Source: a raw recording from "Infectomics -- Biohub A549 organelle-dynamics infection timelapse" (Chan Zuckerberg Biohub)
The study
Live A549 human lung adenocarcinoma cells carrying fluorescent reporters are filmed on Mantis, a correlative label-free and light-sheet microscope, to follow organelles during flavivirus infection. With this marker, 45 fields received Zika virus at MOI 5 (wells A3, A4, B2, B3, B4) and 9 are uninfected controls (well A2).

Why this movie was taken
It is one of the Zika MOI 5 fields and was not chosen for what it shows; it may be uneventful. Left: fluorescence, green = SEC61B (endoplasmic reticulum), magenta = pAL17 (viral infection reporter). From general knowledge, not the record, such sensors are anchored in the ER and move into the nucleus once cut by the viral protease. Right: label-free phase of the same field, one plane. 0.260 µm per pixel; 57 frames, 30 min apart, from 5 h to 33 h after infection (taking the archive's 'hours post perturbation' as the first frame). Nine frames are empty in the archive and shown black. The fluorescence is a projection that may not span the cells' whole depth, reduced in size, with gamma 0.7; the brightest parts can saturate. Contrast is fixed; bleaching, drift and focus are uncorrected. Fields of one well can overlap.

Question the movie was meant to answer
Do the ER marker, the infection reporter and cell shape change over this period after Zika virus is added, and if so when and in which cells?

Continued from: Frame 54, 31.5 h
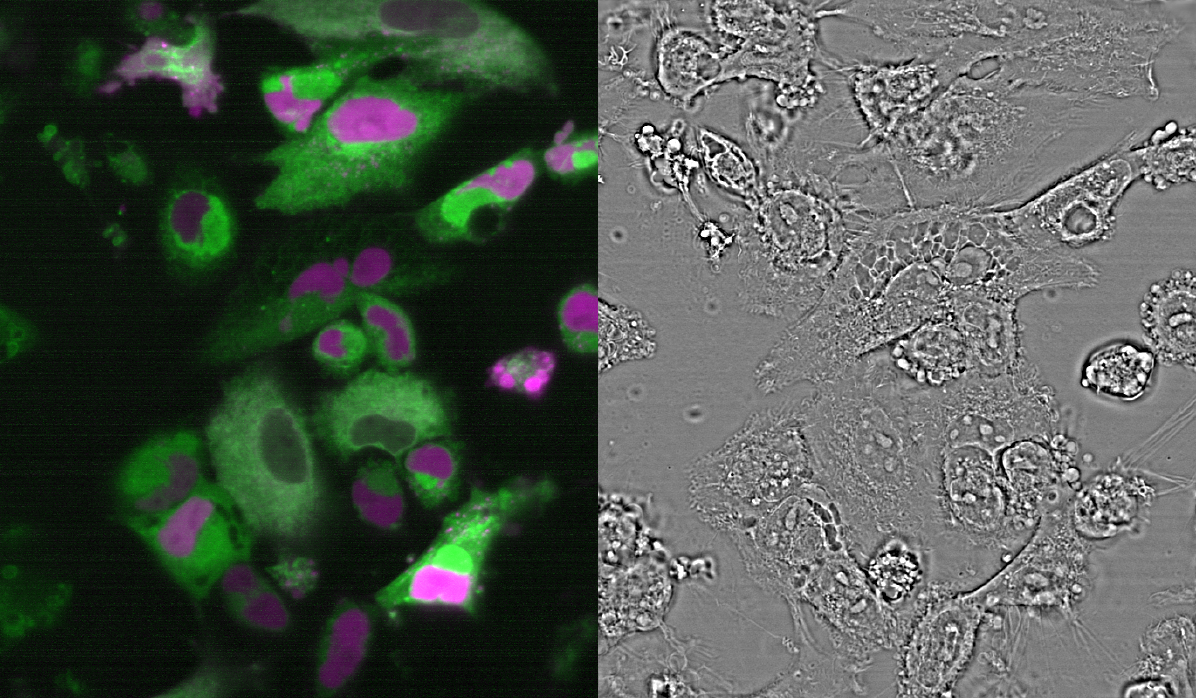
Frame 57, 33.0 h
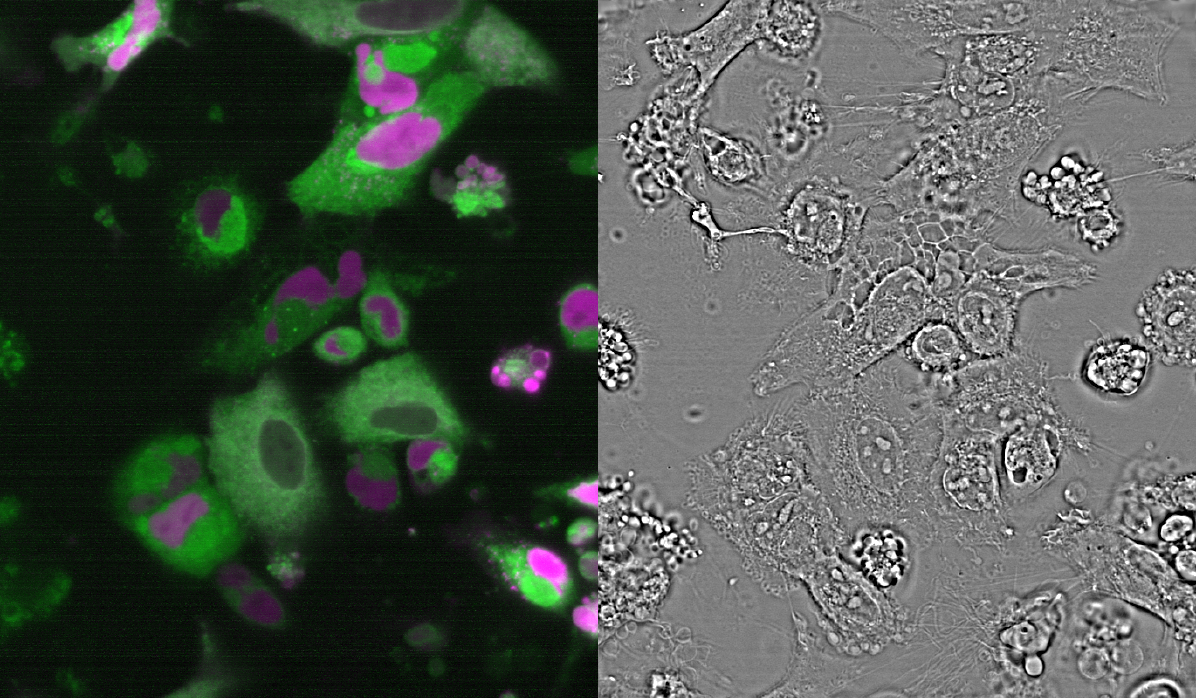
Cells keep dying as the movie ends, but not every collapse is fatal. The upper-right cell suspected of engulfing its neighbour becomes a cluster of blebs between 31.5 and 32.0 h. SEC61B and reporter persist there in separate fragments without daughters, so apoptosis is probable. A reporter-filled nucleus near the bottom disappears between 32.0 and 32.5 h, through death or detachment.

In contrast, the ragged upper-left body elongates and concentrates reporter again in apparently two nuclear regions by 33.0 h. This favours mitosis over a fatal envelope rupture. The brightest cell, its SEC61B mass still indenting an intact nucleus, crawls to the right edge. The vacuolated cell also persists, its compartments still visible.

Across 28 h, the cells shift from frequent division to contraction, vacuolation and death. Nuclear reporter climbs from about the cytoplasmic level before 10 h to roughly four times it by the end in most survivors, and SEC61B-covered area falls by nearly half. Uninfected fields filmed over the same hours keep the ratio below about 1 and an even ER, and their cells roughly double in coverage. Viral protease activity is therefore the best explanation for the reporter shift, and infection for most of the damage, although two central sisters show neither.

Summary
SEC61B marks the ER, where Zika makes and cuts its polyprotein; a cleaved sensor should move into the nucleus. From 5 to about 10 h most cells are spread with a lacy ER, many divide, and nuclear reporter is about level with cytoplasmic reporter, as in uninfected cells. Reporter leaves nuclei at mitosis and refills daughters within about an hour, a soluble pool re-entering rebuilt envelopes.

From 10–10.5 h reporter accumulates in nuclei that are not dividing. The median nuclear-to-cytoplasmic ratio is about 1.0 at 10 h, 2.0 at 12 h, 3.0 at 15.5 h and 4.6 at 19.5 h, then stays at about 3.4–5. Uninfected fields stay near or below 1, and a Zika field from another well rises on a similar schedule. From 11–12 h SEC61B gathers into masses beside nuclei. Some cells contract from 13 h and a first SEC61B-lined vacuole shows near 21 h; contraction is widespread by 24.5 h, and death dominates at 26.5–33 h, leaving bare space.

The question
Largely answered: all three change, in most cells. First the reporter moves (10–15 h across the field; compare 8.5 and 15.5 h), as viral protease cleavage predicts. Fading of the cytoplasmic puncta alone is not evidence, because it also happens without virus. Next come SEC61B masses, absent from the two uninfected fields examined. Shape and survival change last: SEC61B-covered area falls from about 80% to 45% of the field, while in uninfected fields it nearly doubles. In one upper-left cell the ratio rose from 1 to 4.4 over the 7.5 h before it collapsed at 22.5 h.

The order is not universal. An elongated upper cell converted only from 25 h (ratio 1.0 to 7) and stayed attached; a SEC61B-rich cell near the bottom fragmented at 28.0 h with a ratio still about 0.7. Infection is the best explanation for the field's changes, but the controls are overlapping fields of one well, and no stain shows which cells held virus.

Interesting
1. The two central cells that keep dim nuclei (one followed to 33 h at 0.6–0.75), an even ER and a spread shape are sisters from a division at 10.5–11 h. Their cytoplasmic reporter is as strong as in uninfected cells, so weak sensor expression is an unlikely excuse; their mother may have escaped infection, or they restrict the virus. Confidence is fairly high that they lack protease activity, low on why. Stain for viral E protein and double-stranded RNA.

2. SEC61B masses sit beside bent or lobed nuclei for hours, and one returned in a daughter after mitosis. Zika builds an ER-containing replication compartment beside the nucleus (PMC13517270), one-sided in about 80% of infected A549 cells by 24 h (PMC13288479), so the masses are probably that. Lobed and kidney-shaped nuclei also occur in uninfected cells with even ER, so nuclear shape alone does not report infection. Test with NS3 and lamin staining and electron microscopy.

3. From 21.5 to 31.5 h, an upper-right SEC61B-rich cell curves around a dark round body, its nucleus at first a crescent, after a neighbour shrinks there; it dies itself by 32.0 h. This may be engulfment of a dying cell; a vacuole or overlap is possible. Confidence is low. Test with differently labelled cells, three-dimensional imaging and a lysosomal marker.

